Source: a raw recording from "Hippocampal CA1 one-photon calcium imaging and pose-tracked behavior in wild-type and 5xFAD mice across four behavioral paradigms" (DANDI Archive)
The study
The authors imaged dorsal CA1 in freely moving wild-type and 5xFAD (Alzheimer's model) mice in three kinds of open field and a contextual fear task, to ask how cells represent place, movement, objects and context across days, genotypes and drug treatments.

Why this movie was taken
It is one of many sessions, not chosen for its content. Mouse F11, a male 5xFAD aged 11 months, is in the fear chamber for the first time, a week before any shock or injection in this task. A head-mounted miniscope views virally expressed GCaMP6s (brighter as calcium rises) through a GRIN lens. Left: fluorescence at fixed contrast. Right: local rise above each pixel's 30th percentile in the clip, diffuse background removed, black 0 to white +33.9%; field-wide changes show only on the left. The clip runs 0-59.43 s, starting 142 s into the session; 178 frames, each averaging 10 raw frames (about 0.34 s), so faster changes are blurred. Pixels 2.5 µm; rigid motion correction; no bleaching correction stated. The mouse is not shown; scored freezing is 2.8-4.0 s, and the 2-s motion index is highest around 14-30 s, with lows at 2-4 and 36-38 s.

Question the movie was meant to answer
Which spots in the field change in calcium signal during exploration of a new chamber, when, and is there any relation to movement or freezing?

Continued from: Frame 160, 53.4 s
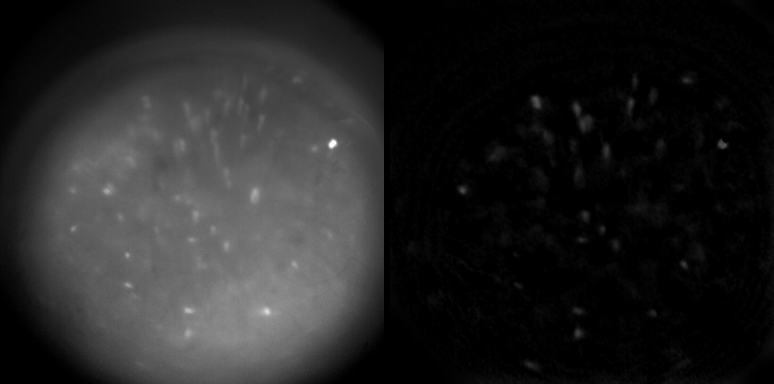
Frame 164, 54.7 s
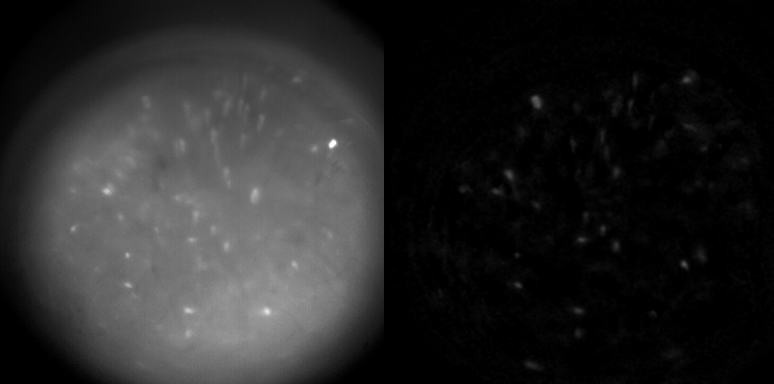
A small group of CA1 cells on the left takes over as several upper cells quieten. A thin process appears there at 53.7 s; by 54.1 s a compact soma-like spot shines at its upper end. The process then fades by 54.7 s while the spot persists more weakly, again fitting a brief burst and faster dendritic clearance. The bright left cell beside it rises at 54.4 s, while the far-left cell fades, so neighbours are recruited at different times.

The two-lobed spot and the elongated cells to its right weaken, but an upper left cell stays raised and the upper right margin cell strengthens modestly. The lower right cell also persists.

The right margin neuron's remnant disappears although its raw fluorescence stays very bright. Its long activity may have raised its 30th-percentile reference, so "baseline" need not mean resting calcium. No freezing is scored.

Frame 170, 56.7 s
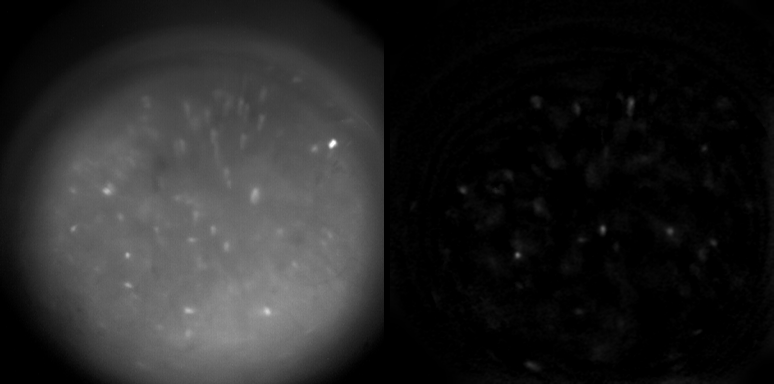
A small CA1 cell below the centre fires a short bout while most of the cells active at 54.7 s fall quiet. It brightens from 55.1 s, peaks near 55.7 s and is fading by 56.7 s. It is probably the same cell that emerged weakly at 51.7 s, now driven harder. No processes light up with it, so the burst may have been modest or its dendrites may lie out of focus.

A compact cell on the lower left climbs more slowly, from about 55.4 to 56.4 s, which suggests repeated spikes. On the left, the thin process and its soma-like spot briefly strengthen again at 55.1 s, then fade, fitting a second small burst.

The upper left, upper right margin and lower right cells decay, while one upper elongated cell and two cells on the right rise after 56 s. The raw background dims as these cells brighten, so a field-wide increase cannot explain them. No freezing is scored.

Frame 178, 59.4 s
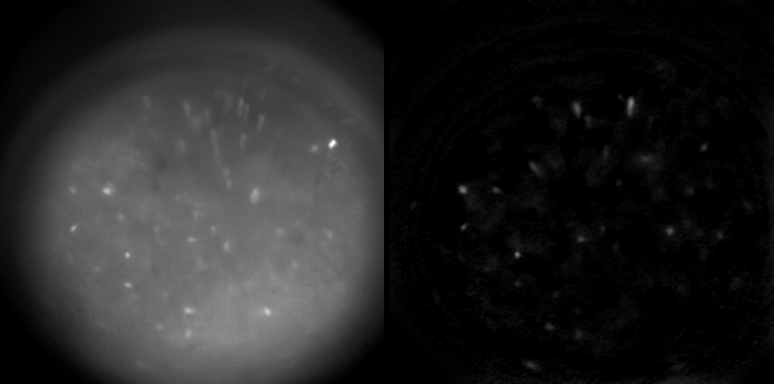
CA1 ends the clip in low-level turnover, with modest activity returning to upper elongated cells and to the left edge of the active field. The small cell below the centre keeps decaying, to about a quarter of its peak by 59.4 s, which fits GCaMP6s fading after its bout. Two upper elongated cells strengthen by 57.8 s and stay raised, suggesting continued spiking, while a neighbour joins by 58.1 s and then weakens. A far-left cell also rises by 57.8 s and keeps climbing to its strongest response of the clip, followed by one below it and another above and left of the central pair by 59.1 s. The compact lower left cell dims until about 57.8 s, then recovers fully by 59.4 s, so it probably fires again.

No strong burst or branching dendrite lights up, and the right margin neuron shows no new rise. Faint lens-edge rings return, so a small shift may contribute to the diffuse patch right of centre.

Over the minute, small, changing groups fired through both high and low motion. With one brief freezing episode and no position data, neither movement nor freezing can be assigned as their cause.

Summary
CA1 neurons, probably mostly pyramidal, report firing through GCaMP6s, which brightens as spikes admit calcium and fades more slowly. Small, changing groups were active throughout the minute. A central pair and the left member of the two-lobed spot, which is two cells, rose together near 10 s and again by 15.8-16.8 s; near 30 s other cells beside them fired instead. Activity also passed among the upper elongated cells, spread widely near 41 s, and ended in weak turnover.

One right margin neuron dominated. It was strong for about 4 s, low by 7.1 s, then burst at 20.8-21.2 s, 28.9-29.2 s and 31.6 s, filling branches that were probably dendrites. It fired more weakly at 46.3 s and fell after 52 s. A bright left cell held at the display ceiling from 32.6 to 35.3 s, two lower cells fired at 35-37 s, one lighting a process roughly 300 µm long, and a left-of-centre neuron burst briefly at 49.0-49.4 s. Branches usually faded before somata, fitting faster clearance from thin dendrites. Lens-edge rings suggest that small tissue or focus shifts shaped some diffuse signals.

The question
Partly answered. The movie shows clearly which spots change and when: the right margin neuron (0-4, 21-52 s), the central pair with the left lobe (10, 16 s), the bright left cell (from 20.8 s, strongest 32.6-35.3 s), two lower cells (35-37 s, again 47-50 s), and the left-of-centre neuron (42.3, 49.0 s). Opposite changes in different cells argue against field-wide brightening.

Individual cells show no consistent relation to movement: cells fired during 14-30 s, when motion was high, and during the 36-38 s low. Pooled over the field, the summed size of calcium rises in each 2-s bin did follow motion moderately (r about 0.55), but so did whole-field brightness (r about 0.5), and the number of distinct onsets did not clearly (r about 0.27). A weak general drive, or a motion-linked imaging effect, could explain this. The oval cell rose across the 2.8-4.0 s freezing but kept rising afterward. The right margin neuron was bright before and during freezing, and again without it. One freezing episode and no position data leave any relation unresolved.

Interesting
1. The right margin neuron stayed at the display ceiling from 28.9 to about 45 s. After the 31.6 s burst its unclipped rim dimmed steadily, so slow clearance explains much of the plateau. That decline halved in roughly 4.5 s, against 2.8 s after the 21 s burst, so some continued spiking is possible; hyperactivity linked to amyloid is only a guess. Confidence is high in the long elevation, moderate in clearance. Unclipped traces, recordings from identified cells, wild-type comparison and plaque staining would test it.

2. The central pair and left lobe rose together twice, possibly an ensemble sharing input. Confidence is moderate for recurrence, low for a true ensemble, because there are only two joint bouts, none near 30 s, and optical blur mixes neighbours. Demixed traces tested against time-shuffled data, with position tracking and later sessions, would show whether the group is real, place-related and stable.

3. Branches lit with somata but dimmed sooner (half in about 1.5 s against 2.8 s after the 21 s burst), sometimes separating bursts that merged in the soma (29.2 and 31.6 s). They probably report back-propagating spikes, which in other work also spread calcium through the dendrites of CA1 interneurons (PMC6428725), so branches alone do not identify the cell. Confidence is fairly high for the timing, moderate for the mechanism. Fast two-photon imaging with dendritic patch recording would test it.

